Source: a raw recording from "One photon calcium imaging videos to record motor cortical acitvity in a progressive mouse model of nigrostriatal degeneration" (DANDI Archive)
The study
The authors image primary motor cortex (M1) repeatedly, at several ages, in MitoPark mice, which gradually lose nigrostriatal dopamine neurons, and in control mice, during a reach-to-grasp task.

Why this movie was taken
It is one of many sessions in that collection and was not chosen for its content. This is control mouse ncb1828 at the 20-week age point, freely moving; no reach times are given. Virally delivered CaMKII-GCaMP6f labels excitatory neurons and brightens as calcium rises when a neuron fires; the cells are listed as layer 5 corticospinal. A head-mounted one-photon microscope views M1 from the side through a prism lens. Left: fluorescence, with out-of-focus glow; blood vessels look dark. Right: local dF/F in the same field, minus its 25 px blur (removing field-wide changes) and zeroed at each pixel's 25th percentile, from -0.3% (black) to +4.4% (white); vessel edges can also show with motion or width changes. The clip runs 0 to 59.45 s, from the middle of the session. Seven 20 Hz frames are averaged per frame (about 0.35 s), so fast events are blurred. No motion or bleaching correction was applied here; scale is not recorded.

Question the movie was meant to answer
How active are M1 neurons during the session, where and when, for comparison across ages and with MitoPark mice?

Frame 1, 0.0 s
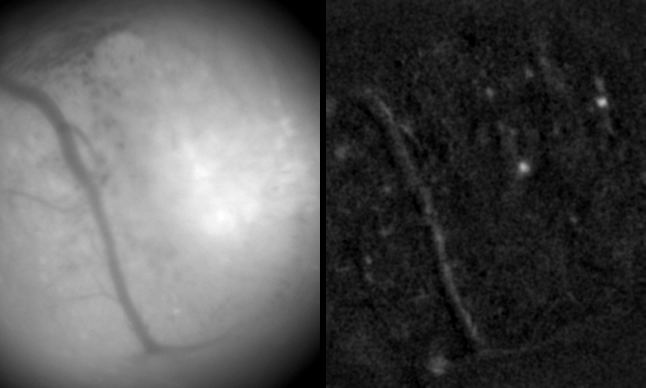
Layer 5 corticospinal neurons of M1 send axons to the spinal cord and help shape forelimb movement. They integrate input from cortex and thalamus along dendrites that climb toward the surface, and dopamine can modulate their excitability and plasticity. When one fires, calcium enters through voltage-gated channels and GCaMP6f brightens, then dims over a few hundred milliseconds or longer as calcium is cleared, so each flash reports a spike or burst at low time resolution. This control mouse, with its dopamine neurons intact, gives the 20-week reference for how many cells fire, where and when.

At this moment firing looks sparse: two compact, soma-sized spots stand well above their local baseline in the tissue beyond the large vessel, with a few weaker ones around them. The brighter outer cell has a faint streak on either side, possibly its dendrite seen side-on through the prism, and a more diffuse spot near the vessel's lower bend may be a deeper, out-of-focus cell. Most of the labelled tissue is near baseline; its strong steady fluorescence reflects indicator and out-of-focus glow, not necessarily firing. The bright band along the vessel is probably slight motion or a change in vessel width. Without reach times, these events cannot be tied to behaviour.

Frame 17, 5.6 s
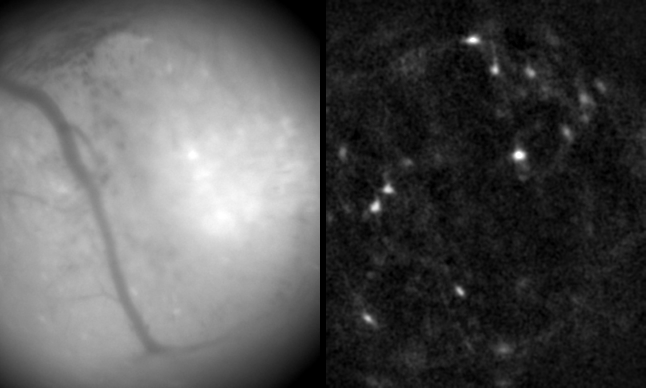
More of the M1 network has become active: roughly a dozen neurons on both sides of the vessel now show raised calcium, compared with two clear ones at the start. At first one neuron carried most of the signal. A cell across the vessel, cut by the edge of the field, rose from near baseline to the strongest response in view by 1.0 s, held it to about 1.8 s and decayed over the next 2 s, as a strong burst would. Few others fired strongly until about 4 s, then cells joined over the next 2 s. Near the vessel, one of two adjacent neurons brightened by 4.5 s and both are strong now, while the cells at the top and lower edge lit up later still. This staggered spread suggests a shared rise in cortical or thalamic drive, perhaps around a movement, though overlapping GCaMP decays can make separate bursts look concurrent.

Membership also changed: the bright outer cell lost over half its signal within about a second, and in the central glow the first cell declined slowly as a close neighbour took over. One upper cell has a thin process, probably a dendrite. The vessel band turned dark within 0.4 s and had largely gone before most somata brightened, making motion an unlikely cause of these flashes.

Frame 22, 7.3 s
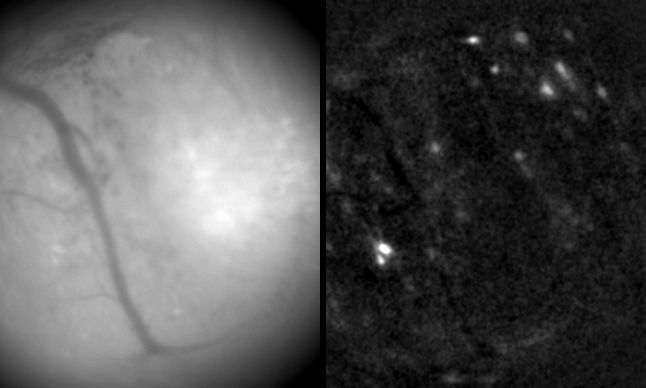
The active ensemble is turning over rather than growing: the neurons that led at 5.6 s have mostly stopped firing strongly, while others have taken over. The pair beside the vessel and the two lower cells dimmed steadily within about a second, as expected when spiking stops and calcium is cleared; the central cell fell more slowly, perhaps because some firing continued. The topmost cell stayed bright until 7.0 s, suggesting sustained or repeated bursts, and its neighbour with the thin process peaked near 6.3 s, then soma and process faded together, which supports the process being its dendrite.

Farther along the vessel, away from the central glow, a new close pair rose from faint at 6.3 s to among the strongest signals by 7.0 s. Several upper outer cells also joined in sequence. Such staggered recruitment probably reflects changing inputs, perhaps across movement phases. The darkening vessel at 7.3 s suggests motion, a focus shift or dilation, so the weakest new spots are less certain.

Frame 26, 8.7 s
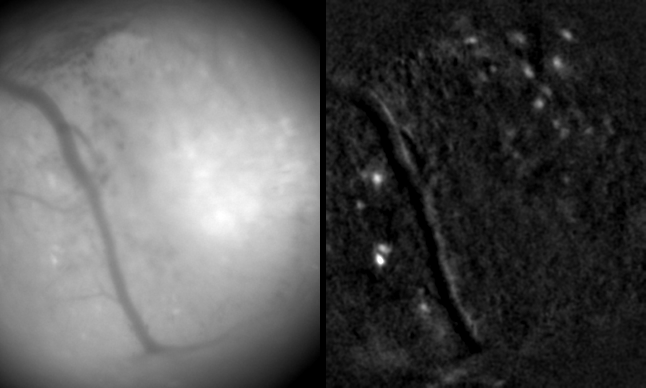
Firing keeps passing between neighbouring corticospinal neurons while the overall number of active cells changes little. In the bright pair away from the central glow, the cell that led at 7.3 s dims steadily while its partner overtakes it by 8.4 s and now dominates. Their offset time courses suggest they share some input but spike separately. On the same side of the vessel, another neuron climbs from faint at 7.7 s to strong now; a nearby one peaks around 8.4 s and is already dimming, and a third appears closer to the vessel's lower bend. Among the upper outer cells, the earlier leaders fade as close neighbours switch on from 8.0 s, and the cell with a trailing process nearer the centre falls to baseline.

Paired dark and bright vessel edges now favour a small sideways tissue shift over dilation. That may accompany body movement. The main flashes stay in place whether the shift is stronger or weaker, so they probably report calcium; the fine surrounding texture does not.

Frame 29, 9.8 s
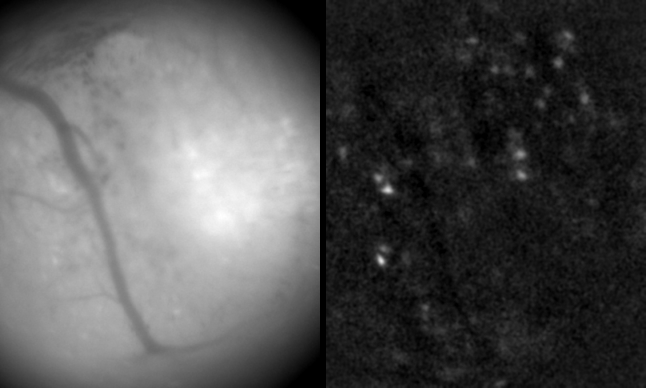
Activity is moving back into the central glow as earlier cells fall quiet. Two neighbouring neurons there rise from near baseline after 9.1 s: the lower one leads at 9.4 s, and by 9.8 s the upper one has caught up. Across the vessel, the strong neuron of 8.7 s fades while an adjacent cell appears at 9.4 s and overtakes it by 9.8 s. Both are visible together, so this is a change between two cells rather than one cell shifting. It need not mean that one drives or silences the other: with about eight neurons bright at once, neighbours can follow each other by coincidence.

The dominant cell of the lower close pair dims only by about a quarter over a second, slower than GCaMP6f alone would usually decay, suggesting continued spiking. The cell near the vessel's bend and most of the upper outer group decline, although one new outer cell joins at 9.8 s.

The vessel-edge signal nearly disappears, so the tissue has probably settled back. The new somata brighten as it does, making motion an unlikely cause.

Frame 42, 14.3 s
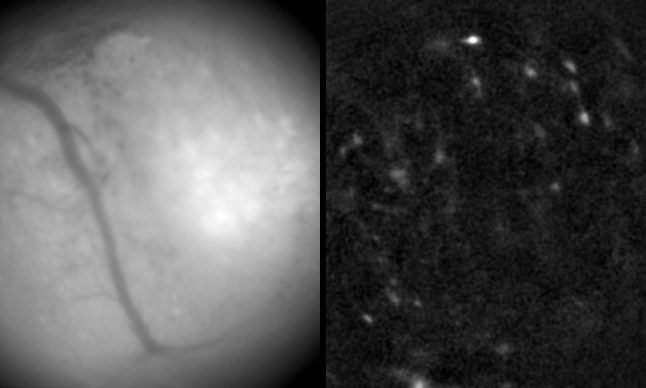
The corticospinal population passes through a lull and then a second wave of firing with a different spatial balance. The central pair and most of the upper outer cells had faded by 10.5 s, as expected when spiking stops, and few strong signals remained at 11.2 s, when paired vessel edges showed another small tissue shift. Firing then rebuilt. One neuron beside the vessel that led at 9.8 s was bright again at 11.9 s, a repeat burst after about 2 s. By 12.9 s a lower outer cell and a new central pair had joined, but these are now dimming.

By 13.6 s the topmost cell, weakly active at 9.8 s, and a row of outer cells dominated. The topmost neuron remains strong, probably from sustained spiking, while the upper two of the row fade. A cell nearer the vessel has kept a thin trailing process since 12.9 s, probably its dendrite. The wave followed the tissue shift, so a body movement might link them, but that is a guess.

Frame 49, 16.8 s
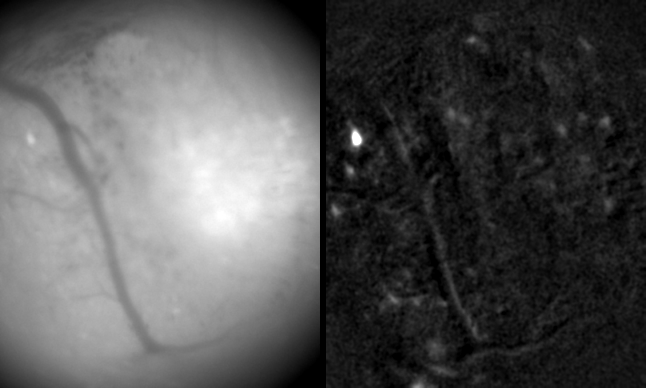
Firing has shifted across the large vessel, away from the central glow, and one corticospinal neuron now dominates. It climbs from faint at 14.3 s to very bright by 15.0 to 15.4 s and stands out even in the unsubtracted fluorescence. There its calcium signal keeps growing after the dF/F display has saturated, reaching about 8% above baseline near 16.1 s and holding that level through 16.8 s. Such a large, sustained rise suggests a strong burst followed by continued spiking, rather than one transient decaying out of sight. A tapering process extends from one end of its soma once the cell is bright, probably its apical dendrite.

Its neighbours fire more briefly. In the pair below it, one cell leads at 14.7 s, but its partner overtakes by 15.4 s and lasts longer. Two cells farther down appear at 14.7 s and fade by 15.4 s; another peaks near 16.4 s. Meanwhile, the topmost neuron declines and the outer row weakens.

The vessel edges reappear clearly only at 16.8 s, after this recruitment, so the suggested order of tissue shift then firing does not hold here.

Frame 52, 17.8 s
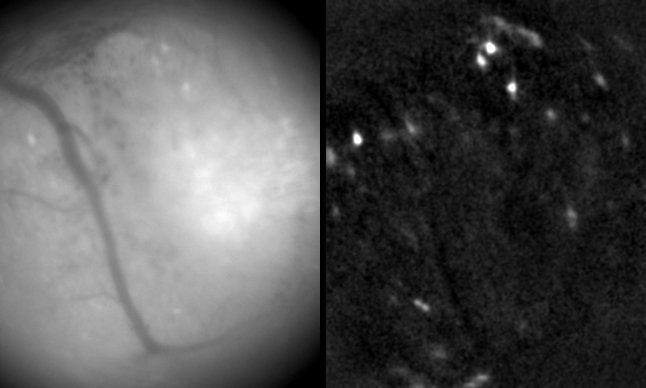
Three upper neurons are recruited nearly together, so strong firing is no longer confined to the dominant cell across the vessel. They are faint to modest at 17.1 s, clear by 17.5 s and very bright at 17.8 s, when they also stand out in the unsubtracted fluorescence. In the close pair, the upper cell leads and its partner catches up about one frame later; the third rises alongside them. This near-synchrony suggests a shared excitatory input driving bursts, with slightly different thresholds or input strengths. An elongated signal beyond the pair appears as they peak and may be dendrites or out-of-focus cells.

The dominant neuron stays bright, but its bright area narrows and its process fades, suggesting that its calcium is now falling. Its lower neighbours also weaken.

Recruitment reaches well beyond the trio: the number of bright sites rises from about five at 17.5 s to sixteen at 17.8 s as weaker outer, lower and field-edge cells join, though most of the central glow stays quiet. The paired vessel edges largely vanish by 17.1 s, before the main rise, so motion is unlikely to explain it.

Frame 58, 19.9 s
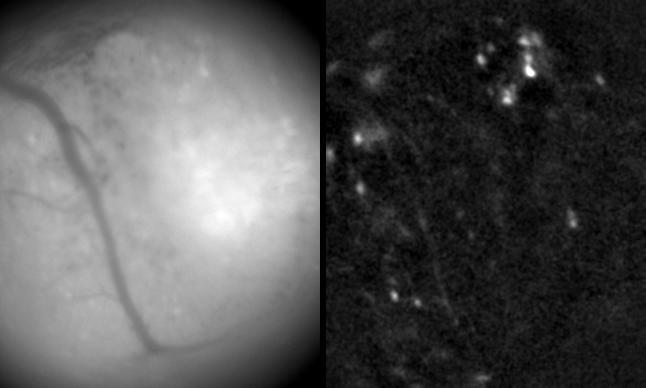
The near-synchronous trio breaks up as each corticospinal neuron's firing ends at its own time, and close neighbours take over. The third cell and the pair's upper member are down to about half of their peaks by 18.9 s, while the lower member peaks later, near 18.5 s, and then dims, probably because it kept spiking. A shared start therefore did not impose a shared duration. The elongated signal brightens around 18.2 to 18.5 s and then fades much as the lower member does. It could come from out-of-focus cells driven by the same input, which its two compact ends favour, or from the pair's own dendrites; timing cannot separate these.

Beside the trio, a new neuron appears at 19.2 s and dominates by 19.6 s, as another rises next to the fading third cell. An outer cell peaks near 18.5 s with a thin process, probably its dendrite, then decays.

Across the vessel, the formerly dominant neuron continues to decline, while broad signals near it could be out-of-focus cells. They emerge as vessels and a side branch brighten, suggesting tissue shift or narrowing, but persist at 19.9 s when those vessel signals weaken, favouring real activity.

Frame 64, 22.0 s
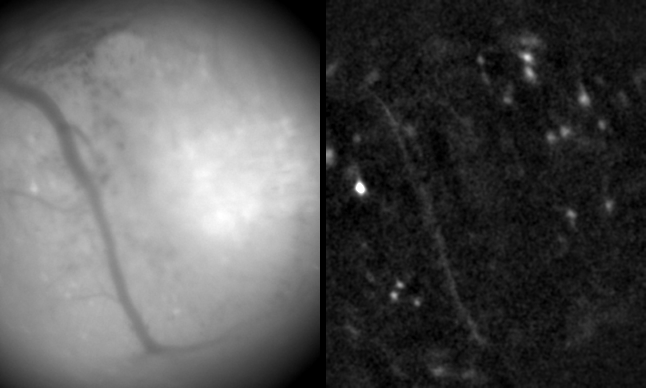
Firing moves to new sites as the upper cluster winds down. The neuron that led there at 19.9 s dims gradually. Its upper neighbour holds a moderate signal until 21.7 s, then brightens again at 22.0 s and edges ahead, which suggests a new burst its partner does not share; the cell below them fades sooner. This again fits separate spike trains ending at different times.

Across the vessel, one corticospinal neuron strengthens by 20.6 s, dips slightly around 21.3 s, then reaches its strongest signal at 22.0 s, visible even in the unsubtracted fluorescence. The second rise before full decay suggests renewed bursting. The broad signal above it fades by about 21 s. In the lower group, one cell leads at 20.6 s, but three close neighbours are visible at 22.0 s.

At the outer side of the central glow, a neuron peaks around 20.6 s and decays, then several upper outer cells appear together at 22.0 s, possibly through shared input.

The vessel signal persists from 20.3 s, suggesting a sustained tissue shift or narrowing; the spot beside its branch may therefore be vascular rather than neuronal.

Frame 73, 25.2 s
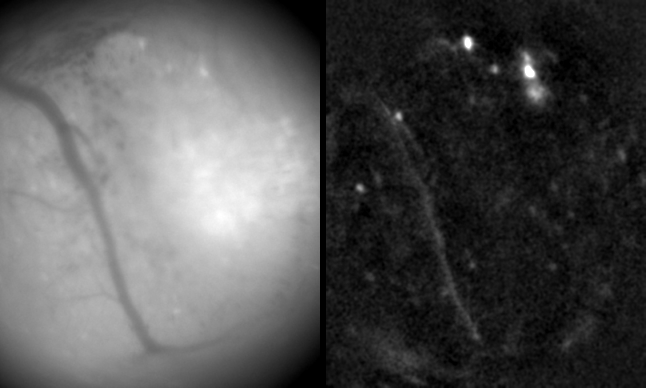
Corticospinal firing contracts from a scattered ensemble into a small upper group. The bright neuron across the vessel stays strong until about 23.1 s, then declines steadily to a moderate signal by 25.2 s, as expected when its bursting ends. The lower group and most outer cells also fade.

In the upper pair, the two cells burst in turn. The upper member is strongest at 22.4 to 22.8 s and dims by 23.8 s, when its partner is weak too; then only the lower one surges, from near 24.1 s to very bright by 24.5 s. The broad signal below it may be an out-of-focus cell. Another upper neuron appears by 23.8 s with a thin process, peaks around 24.1 to 24.5 s and is weaker by 25.2 s. Soma and process brighten and fade together, so the process is probably its dendrite. A neighbour follows it, rising from faint at 24.1 s to very bright now.

The vessel signal weakens at 23.1 s, then returns by 23.8 s. The new compact spot on the vessel wall appears only later, so it could be a neuron, but a vascular origin remains possible.

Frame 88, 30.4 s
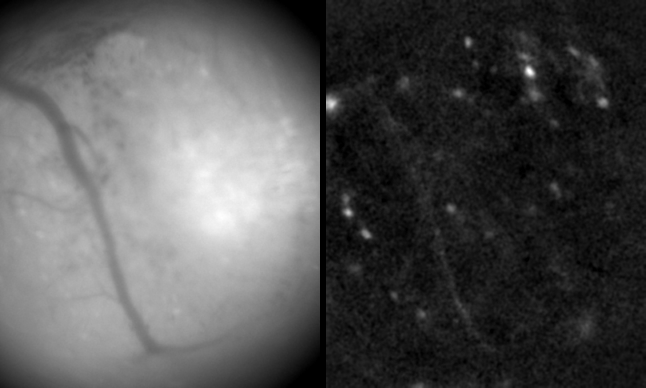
The upper group holds activity for about 4 s, then corticospinal firing spreads out again. The neuron that rose last at 25.2 s keeps rising to about 26.3 s, some 8% above baseline in the unsubtracted fluorescence, stays very bright through 28.0 s, then weakens by 30.4 s, consistent with sustained spiking that tapers off. The lower member of the upper pair dims at 26.9 s, brightens again by 28.0 s and declines only slowly, suggesting renewed bursting. The broad signal below it dips and recovers in parallel, so it could be a co-driven out-of-focus cell or part of the same neuron. Two small neighbours appear around 28.0 s and fade by 29.4 s. In the central glow, one neuron stays active from 25.9 to 29.4 s, joined by a close second signal from 28.7 s.

By 30.4 s, scattered outer cells and a row across the vessel strengthen as these leaders fade, probably reflecting a change in input. The vessel signal changes little as they rise, making motion an unlikely cause. The spot on the vessel wall peaks at 25.5 s, halves within about a second and is gone by 28.0 s; this GCaMP-like decay favours a neuron, without excluding a vascular origin.

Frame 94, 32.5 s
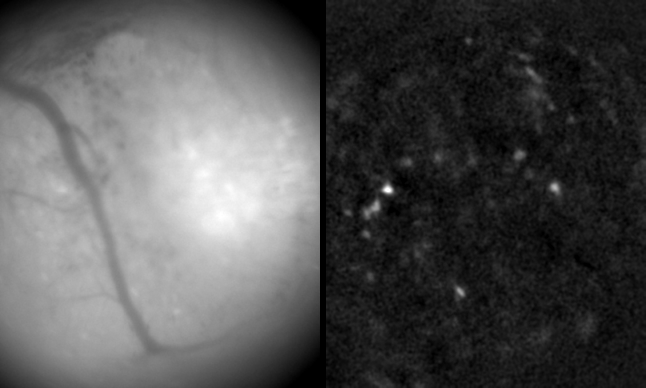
Corticospinal firing shifts away from the upper cells toward the tissue across the vessel and, more sparsely, into the central glow. The upper group and outer arc stay active until about 31.5 s, then fade, suggesting that their bursts end at similar times. Across the vessel, the two leading neurons dip at 30.8 s, surge together at 31.1 to 31.5 s, then decay. Their shared rise fits common input, though the dip coincides with a vessel shift and may be partly motion or focus.

A neuron closer to the vessel takes over, appearing by 31.8 s and staying very bright from 32.2 s, visible even in the unsubtracted fluorescence. The weaker cluster beside it, rising in step, could be neighbouring cells or its own processes. One central neuron brightens from 31.1 s and stays active, a second joins at 32.2 s, and a cell beside the lower vessel appears by 31.8 s. The vessel signal peaks at 31.1 s and largely disappears before this new recruitment, arguing against motion as its cause.

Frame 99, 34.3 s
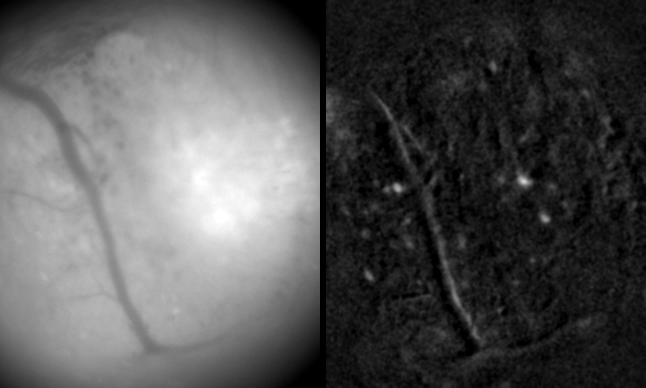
Corticospinal firing passes to close neighbours on both sides of the vessel. The neuron that led across it stays bright to 32.9 s, then fades, while an adjacent cell nearer the vessel rises from faint at 33.2 s, is close to it at 33.6 s and leads by 33.9 s. Both are visible together, so this is a handover between two cells. The cluster beside the old leader is still brightening at 32.9 s, when the leader has been dimming for about 0.7 s, and only then fades. A cell's own processes would be expected to follow its soma more closely, so the cluster is probably neighbouring neurons that burst slightly later. A lower neuron there builds up to about 33.6 s and declines slowly, probably with some continued spiking.

In the central glow, the two earlier cells fade at different times as a new one appears at 33.6 s and strengthens. Two upper cells fire only briefly, around 33.6 to 33.9 s.

Strong paired vessel edges at 34.3 s indicate a sideways tissue shift. The main recruitment precedes it, but a second central cell brightens sharply only then, so its rise is less certain.

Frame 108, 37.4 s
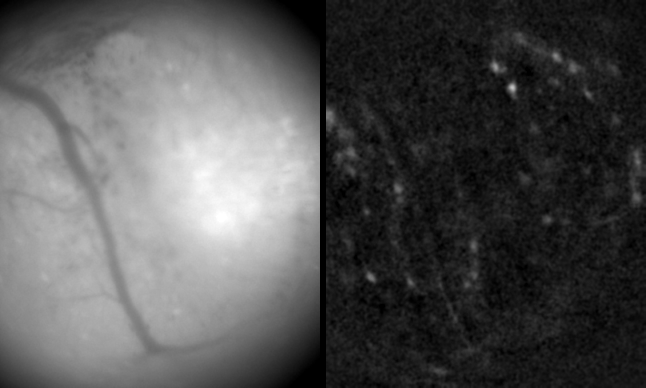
Corticospinal firing first thins out to its quietest stretch since the first seconds, then resumes mainly in upper and outer cells. The two bright central neurons dim by 35.0 s but remain at the same sites once the vessel-edge signal weakens, so the second cell's rise, uncertain at 34.3 s, was probably real activity. Several central and outer neighbours fire weakly around 35.0 to 35.3 s, then mostly fade by 35.7 s. Across the vessel, one lower neuron peaks near 36.4 s and declines, when it is one of only a couple of cells still bright.

Between 36.4 and 37.1 s, two upper neurons and several outer cells rise together, which suggests shared excitatory drive, while most of the central glow stays quiet. The lower of the two upper cells leads, and both stand out in the unsubtracted fluorescence. One elongated outer cell was active from 35.7 s and dims as the others join, so its input or threshold probably differs. By 37.4 s, activity also strengthens across the vessel and in a short row beside it. A slight sideways tissue shift accompanies the start of the upper rise, at 36.4 to 36.8 s, but the somata stay bright at 37.4 s after it has reversed, so motion is an unlikely cause.

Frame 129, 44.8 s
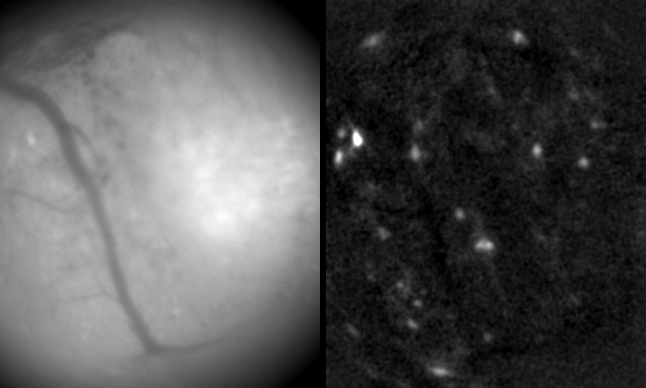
Corticospinal firing centres on a small cluster across the vessel, where one neuron stays active while its neighbours take turns. At 38.5 s it is the dimmer of a close pair. Its partner fades by 41.3 s as two other neighbours appear, and it strengthens through further rises near 39.9 and 41.6 s to a peak at 43.4 to 44.1 s. By 44.8 s it is dimming, and a fourth neighbour, not evident at 43.4 s, dominates, is visible even in the unsubtracted fluorescence, and may show a thin dendrite. This lies at the same site as the neuron that dominated near 16 s, so a single cell has probably led twice, about 30 s apart. Repeated rises over 6 s far outlast a single GCaMP6f transient, so the persistent cell was probably bursting again and again.

Two outer neurons also burst repeatedly and largely out of step: the upper peaks near 39.5, 41.3 and 43.8 s, the lower near 38.8, 40.6 and, most strongly, 42.0 s. The upper group thins out by 42.3 s, then central, upper and lower neurons join by 44.8 s, suggesting broader drive.

The vessel turns bright at 41.3 s, dark at 42.3 s and double-edged at 43.4 s, yet the cluster stays in place, favouring calcium over motion. The spots near the vessel wall are less certain.

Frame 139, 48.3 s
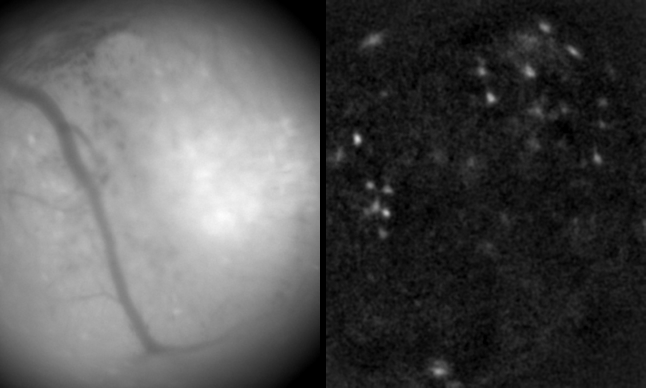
Corticospinal firing briefly becomes the most widespread so far, then settles into a short row of neurons across the vessel before jumping to the upper group. At 45.1 to 45.5 s about 17 sites on both sides of the vessel are bright together: central, outer and upper cells and a lower chain. Most then fade within a second or so. This suggests a drive shared across the field. A small tissue shift at 45.1 s has reversed by 45.5 s while the cells stay bright, so motion alone does not explain it. One upper cell, with a faint process that is probably a dendrite, peaks at that moment.

In the row, the lowest cell is already faint at 44.8 s and the middle one joins at 45.5 s, but the upper cell rises fastest, bright by 45.8 s and leading by 46.2 s. It then dims first while the middle cell holds, and by 48.3 s two other neighbours appear beside them, so their spiking ends separately. The dominant cell above holds about 7% above baseline to about 46.6 s, then declines, probably because sustained spiking is ending.

After a lull in the upper group at 47.6 s, several upper neurons are active together at 48.3 s, fitting a fresh drive. Faint vessel edges at 46.5 to 47.2 s are gone by then, making motion an unlikely cause.

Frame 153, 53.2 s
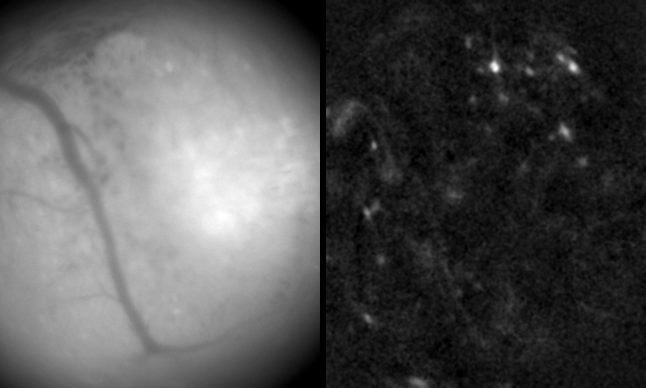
Corticospinal firing concentrates in the upper group for about 3 s, then passes to close neighbours. Two upper neurons that were moderate at 48.3 s are very bright by 49.0 s, visible even in the unsubtracted fluorescence, while the active cell just below them gives way to an adjacent one. A fourth neuron joins by 50.0 s. The strongest cell stays bright until 51.4 s, and both leaders are much weaker by 52.5 s. This plateau suggests continued spiking under sustained, partly shared drive.

An outer neuron takes a short turn, peaking near 52.1 s, before the one beside it strengthens by 53.2 s. By then a neighbour of one former leader dominates, with a thin process, probably its dendrite, while another outer neuron active since 50.0 s persists. The upper cell nearer the central glow that joined at 49.0 s fades by 51.4 s.

Across the vessel, the row is mostly quiet by 50.0 s, but a neuron cut by the field's edge is among the strongest in view at 50.4 to 51.1 s. It lies where the brightest cell of the first seconds was, so it probably fired again. Drive is therefore not uniform across M1. The vessel is brightest around 50.0 to 50.4 s, after the upper surge, suggesting a shift or narrowing; the broad band at 53.2 s is probably vascular too.

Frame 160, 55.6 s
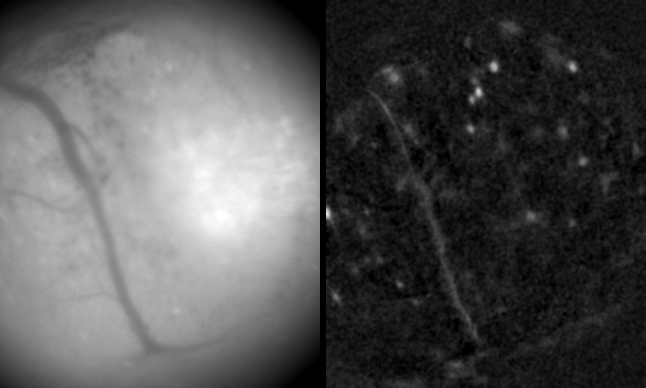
Firing in the upper group passes to a tight cluster of close neighbours as its leaders wind down. The neuron that dominated at 53.2 s strengthens by 53.5 s, then dims from 54.6 s. Its thin process fades before the soma, as might happen if calcium clears faster in a thin dendrite, or if the weaker signal simply drops below detection. An outer neuron rises with it, just as strong from 53.5 to 54.2 s, and declines afterward at a similar pace, so the two may share a drive even though they are well separated. Just below the first, a neuron climbs from faint to strong between 53.2 and 53.9 s. An adjacent cell appears by 54.9 s and leads by 55.3 s, with a third, weaker signal alongside. Since the two stronger cells are visible together, this is another handover, though nothing here shows that one affects the other.

A second outer neuron also fades as the one below it rises by 54.6 s. Across the vessel, the lower cells decline after 53.9 s, while one at the field's edge becomes bright by 55.3 s.

The vessel brightens progressively from 53.9 s, suggesting tissue shift or narrowing; the diffuse new spot beside its upper end is therefore uncertain.

